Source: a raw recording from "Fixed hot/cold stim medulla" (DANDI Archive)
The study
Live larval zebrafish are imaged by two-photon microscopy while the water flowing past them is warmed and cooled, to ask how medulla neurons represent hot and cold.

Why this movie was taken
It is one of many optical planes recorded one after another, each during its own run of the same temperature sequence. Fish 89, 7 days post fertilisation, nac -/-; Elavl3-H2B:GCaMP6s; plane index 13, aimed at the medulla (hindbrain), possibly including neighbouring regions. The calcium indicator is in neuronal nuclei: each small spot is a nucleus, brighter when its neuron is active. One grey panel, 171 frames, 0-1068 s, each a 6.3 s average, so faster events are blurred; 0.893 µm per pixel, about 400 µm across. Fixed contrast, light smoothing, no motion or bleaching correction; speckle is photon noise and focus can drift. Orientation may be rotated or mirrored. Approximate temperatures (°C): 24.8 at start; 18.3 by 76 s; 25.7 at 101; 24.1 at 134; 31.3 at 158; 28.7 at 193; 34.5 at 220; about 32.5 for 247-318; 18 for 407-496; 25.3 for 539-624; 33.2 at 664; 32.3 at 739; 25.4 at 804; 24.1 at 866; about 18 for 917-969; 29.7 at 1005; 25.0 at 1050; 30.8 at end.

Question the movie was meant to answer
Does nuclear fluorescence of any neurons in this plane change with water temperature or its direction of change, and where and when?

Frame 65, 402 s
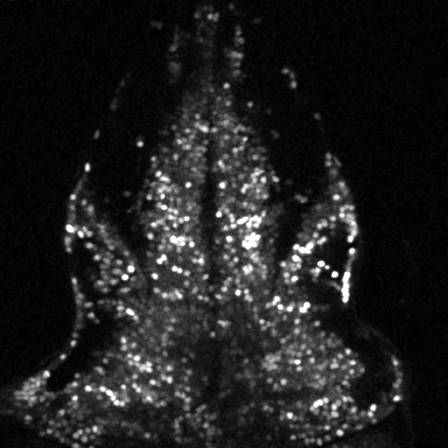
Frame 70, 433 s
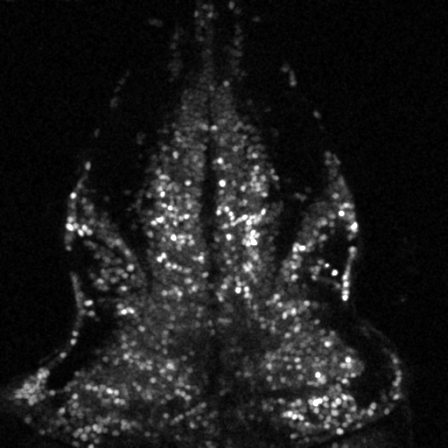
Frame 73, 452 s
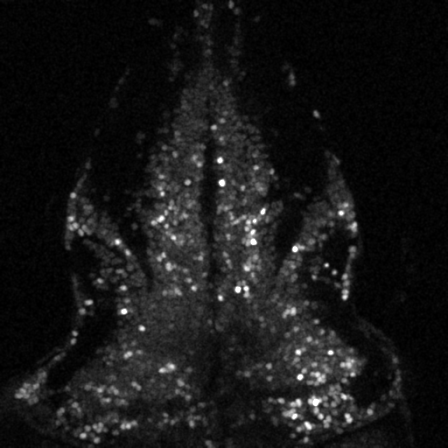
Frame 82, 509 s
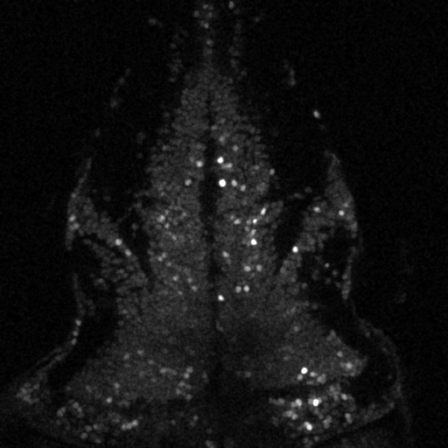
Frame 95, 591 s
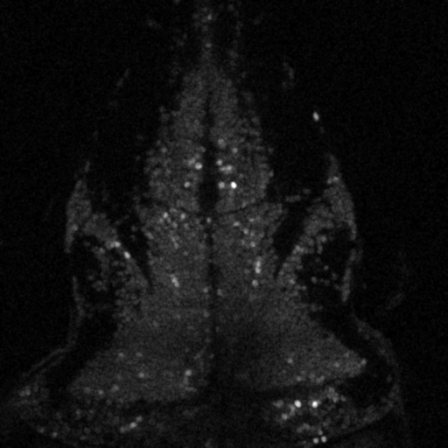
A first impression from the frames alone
Cold and burst ensembles differ in anatomical geometry as well as membership. Cooling (69-82, 396-433, 911-961 s) recruits widespread cells, including short transverse or oblique rows across each half and the outer rims of the lateral groups. The 597 s burst instead favours the lateral medulla, the inner margins of the lateral groups and a longitudinal column in one broad end, while the outer rim and much of the rostral tissue stay dim. Earlier work shows that larval hindbrain neurons are organised in longitudinal stripes by cell type and in segments along the body axis. The burst may therefore follow cell-type or motor columns, and cold a segmental sensory arrangement. The geometry is my inference; the difference in spread is visible.

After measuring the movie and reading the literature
Cold and movement-like bursts light different hindbrain cells
In a young zebrafish, cooling the water and brief bursts that usually come with body twitches brighten largely different hindbrain nerve cells in different places, but the cold cells show no sign of the crosswise rows first suggested.

Cooling and the brief 597 s burst brighten largely different neurons in this hindbrain plane, but the proposed row-versus-column geometry is not supported.

No tail recording, paralysis, atlas or transmitter marker was available, so motor identity and cell type are untested. The row test came out against the claim: neighbouring cold pairs are no more transverse than locally shuffled labels (0.347 versus 0.333), and none of 18 cold epochs in six movies shows a transverse excess. The test reliably finds rows holding half the cells, not sparser ones.

Membership does differ. Of 133 top nuclei per event, coolings share 65-87 and the 597 and 993 s bursts share 86, but cold and burst share only 17-24, where chance gives 20. Of 52 nuclei in all three coolings and 86 in both bursts, three are common.

Position differs too. In the lateral groups 25 of 31 nuclei at 597 s and 21 of 25 at 993 s lie on the inner half; for the three coolings it is 7 of 27, 13 of 34 and 9 of 28. I drew those regions after seeing the maps, so I also trained on one hemisphere and tested on the other: position predicts the class here (AUC 0.75) and in five of five other movies (0.72-0.83), above every shuffle. The rostral burst column is elongated only on the left, and in plane 17 the burst contains a transverse band.

Motion is the main caution. The peak burst frames are the most smeared in the movie, and each averages 6.3 s. As sharpness returns and the burst decays, overlap with cold rises to 36-50 of 133 by 609-616 s; the inner bias persists at 609 s (18 of 24), but the position score is then only 0.63. Smear or decay may therefore exaggerate the separation. It is unlikely to create it: the two bursts have opposite displacement yet the same cells, and shifted frames without a burst do not resemble them.

The bursts are probably movement-related. Twelve of 16 burst frames rank among the ten most smeared of 171, and no cold-peak frame does better than rank 19; one event in fish 85, both in fish 73 and one in plane 17 are exceptions. Cold activity may be thermosensory, since dorsal planes show sparse selective responders, but cooling to 11 °C is known to cause a general hindbrain calcium surge (PMC8996001).

The source paper was not found. Swim-locked hindbrain stripes are known (PMC6134141). What remains new is the comparison of both sets in the same nuclei and the inner-outer split, seen in one plane of one fish.

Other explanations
1. Motion or focus shift makes the burst map (about 6% as the whole; likely a partial contributor). For: -1.3 px jump, peak frames are the most smeared, and overlap with cold rises from 18-24 to 36-50 of 133 as sharpness returns and the burst decays. Against: same cells at opposite displacement, focus-shift controls unlike the burst, inner-side bias still 18 of 24 at 609 s. The later rise may also be decay of the burst leaving baseline differences; the two were not separated.
2. Direct cold physiology, e.g. slower calcium clearance (about 30% as a major contributor). For: cooling to 11 °C gave a widespread hindbrain calcium surge (PMC8996001). Against: here cooling stops near 18 °C and in planes 0 and 4 sparse selected nuclei respond, repeatedly.
3. Cold = segmental rows, burst = cell-type columns (about 5% for the pair). For: left-sided column. Against: no row orientation; plane 17's burst contains a transverse band; in fish 85 and 73 the cold sets of the two longer coolings lean longitudinal (p 0.02-0.08, uncorrected).
4. Burst is a warming response (about 5% as sole cause). For: 993-999 s lies in the 978-1005 s warming. Against: 597 s lies at steady 25 °C with 86 of 133 shared cells.
5. Spontaneous or seizure-like event with secondary twitch (about 10%): 6.3 s averages cannot order the two.

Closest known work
Nearest: PMC6134141 (passages opened): hindbrain activity during visually evoked swimming in restrained larvae; the swim cluster falls in the medial-most engrailed1b glycinergic stripe, and the transmitter stripes of Kinkhabwala et al. are summarised. Same: movement-locked hindbrain cells with stripe-like anatomy. Differs: no temperature; medial stripe, while the burst here is laterally biased.
PMC8996001 (passages opened): gradual cooling to 11 °C gives a pretectal and hindbrain calcium surge, earlier in hindbrain. Same: cold-linked hindbrain rise. Differs: colder, read as physiological, no comparison with a burst set.
PMC12393609 (passages opened): motor- and non-motor-associated hindbrain groups in larvae imaged with tail movement. Differs: dopamine depletion, no thermal map.
PMC4244806 (passages opened): nuclear GCaMP3, eye-movement cells; method only.
Left as new: cold and burst sets compared in the same nuclei, with an inner-outer split of the lateral groups.

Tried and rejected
Plane shift as full cause (shift controls; later-frame control only partly reassuring). Row orientation at two thresholds in main with planted-row positive controls, and at one threshold in all six movies: no transverse excess for cold. Plain midline distance does not separate the sets within the lateral groups (p 1.0); only the oblique axis chosen afterwards does. The 521 s event is a weaker repeat (68 and 74 of 133 shared; rank rho 0.24-0.40). The lateral-group split was not measured in the other movies.

